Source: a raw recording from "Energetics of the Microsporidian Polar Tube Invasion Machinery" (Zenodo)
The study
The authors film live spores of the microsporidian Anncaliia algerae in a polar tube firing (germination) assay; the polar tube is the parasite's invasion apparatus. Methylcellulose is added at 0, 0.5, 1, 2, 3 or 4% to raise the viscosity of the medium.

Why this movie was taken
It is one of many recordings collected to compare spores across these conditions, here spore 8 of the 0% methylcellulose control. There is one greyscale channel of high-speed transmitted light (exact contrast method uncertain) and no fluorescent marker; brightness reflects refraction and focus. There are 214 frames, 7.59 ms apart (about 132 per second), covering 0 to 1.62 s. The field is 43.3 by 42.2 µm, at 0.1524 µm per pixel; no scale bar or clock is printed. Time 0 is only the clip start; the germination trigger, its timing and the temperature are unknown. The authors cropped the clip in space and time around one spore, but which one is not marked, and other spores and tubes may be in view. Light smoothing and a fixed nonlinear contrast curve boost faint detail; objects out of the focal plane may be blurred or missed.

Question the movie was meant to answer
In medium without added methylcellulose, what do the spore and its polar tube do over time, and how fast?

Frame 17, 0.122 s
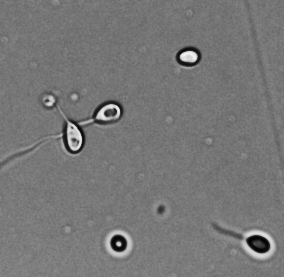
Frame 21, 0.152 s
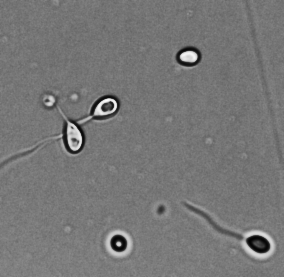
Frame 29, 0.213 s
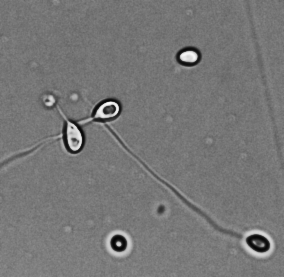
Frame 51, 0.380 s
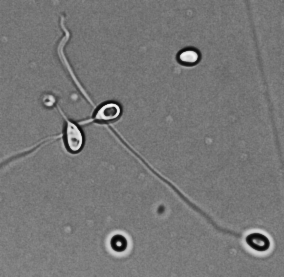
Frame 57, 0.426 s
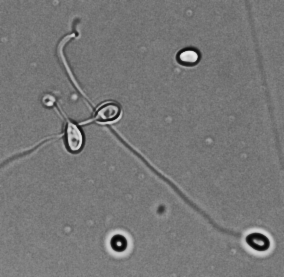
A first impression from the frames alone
A thicker tube segment seems to follow behind a thin leading segment during fast elongation. Seen: at 0.183 s the tube is thick and dark near the spore but thin and faint near the tip. Beyond the crossed spore it is thin and faint at 0.228 s, but by 0.274 s the same stretch is much thicker and has a blunt end. At 0.319 s a thick shaft ends near a bend and a thinner, wavy piece lies ahead. Inference: material may enter and distend the tube just behind the everting tip, so it would be loaded by about 0.3 s, a second before release. The notes do not describe this thickening. Tube rising into focus could mimic it.

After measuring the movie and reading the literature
Blur and focus probably mimic a filling front
The firing tube looks thin near its tip and thicker behind, but no wave of filling trailing the tip was found; smearing of the whipping tip and tilt through focus probably explain the look.

Not settled first: exposure time and tube depth are unknown, so blur and tilt cannot be proved, and a statistical link between motion and faintness was found in only one stretch of one movie.

Microsporidia infect by turning a long tube inside out and passing the cell through it. The first reader saw a thin leading piece followed by a thicker one and proposed that material swells the tube just behind the tip. If so, a thin-to-thick boundary should travel behind the tip.

The appearance is real in this one event: the newly fired end is faint in frames 24-26 and 30-33, and strong from frame 34. But the end is often a double or fan-shaped image, as a tube shifting during an exposure would give. At frame 34 three neighbouring bands jump together (50/33/32 to 92/90/86). Lags from tip arrival to 80% of plateau are 3, 3, 2 and 1 frames going outward, the opposite of a front that falls behind. Before the crossed spore, 8 of 10 points have a lag of 0-1 frame, and the two exceptions do not form a series. In four other movies, 28 of 31 points have a lag of 0-1 frame: 10 of 10, 8 of 9, 6 of 8, and 4 of 4 usable rows in 4% methylcellulose. A front closer than one frame to the tip would be missed.

Smearing frame 34 sideways by about 7 pixels gives the contrast of frame 33 (32.0 against 32.4; hand-set). Against this, frames 31 and 32 are fainter still, and movement predicted contrast only beyond the crossing (rho -0.44), weakly before it, and not in spores 12 or 3. Depth motion may contribute.

The lasting thick-to-thin gradient along the shaft stays in place, as a tilted tube would look; stage focus was steady. Near the spore, contrast nevertheless fell by about a third by frame 32, which is unexplained and not filling. At the kink a wide zone creeps 1.2 um, with falling contrast.

The measure sees emptying: contrast beyond the crossing falls from 51-59 to 14-17 at release. So the tube probably holds contents or unfired tube soon after the tip passes; which one is untested.

Light smoothing and the contrast curve were applied to all frames alike and cannot make a time change; averaging over each exposure can. Wider filled tubes are known in Nosema (PMC10865828) and Vairimorpha (PMC10931468), and early nuclear entry in A. algerae (PMC7526891). Nothing supported is left as new.

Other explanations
1. Fill front trailing the tip (first reader), about 5%. For: same stretch goes thin/faint to thick. Against: lags 3, 3, 2, 1 shrink with distance; 28 of 31 points elsewhere have no lag over 1 frame. A front within one frame (7.6 ms) of the tip cannot be resolved.
2. Tip moving in depth into focus as it settles, without much sideways blur, about 15%. For: frames 31-32; weak motion relation. Against: split images. It is also an imaging effect.
3. Real slow widening near the kink at f38-51, about 5%. For: width rises. Against: contrast falls, and the kink swings in depth.
4. Stage focus change, display scaling or repeated frames: under 1%; reference spore steady, background 119 in the frames printed, no identical frames.
Side statement, not a rival: the tube already has contents, or unfired tube inside it, soon after the tip passes (about 80%). For: plateau contrast persists then falls several-fold at release. Untested: what those contents are.

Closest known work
Nearest: PMC10865828 (passages opened): Nosema bombycis tubes are 80-110 nm without vesicles and 120-205 nm with them, an elastic tube. Same: contents widen the tube. Differs: other species, fixed snapshots, no front followed.
PMC10931468 (passages opened): Vairimorpha necatrix cargo-filled tubes over 120 nm, empty under 120 nm, internal diameter nearly doubled. Differs: static cryo-ET; authors say states may be before or after cargo passage.
PMC7526891 (passages opened): A. algerae nuclei begin to enter the tube about 500 ms after firing starts, before full extension. Same: loading before extension ends. Differs: nuclear dye, not tube width.
PMC10942582 (source, passages opened): tube-in-tube eversion model.
Not opened: PMC10468886, PMC10381864.
Left as new: nothing supported.

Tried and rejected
Wide signed integral as a blur-proof measure: near zero and noisy, uninformative. Shift against contrast as a general test of blur: supportive in one stretch only. First automatic arrival times in 4%: spoiled by spores and drift; only 4 of 7 rows usable when redone. Width table along the shaft was cut off, so width was read only at the kink; elsewhere contrast stands in for it. Centreline traces on faint segments are noisy. Two scripts failed on import.

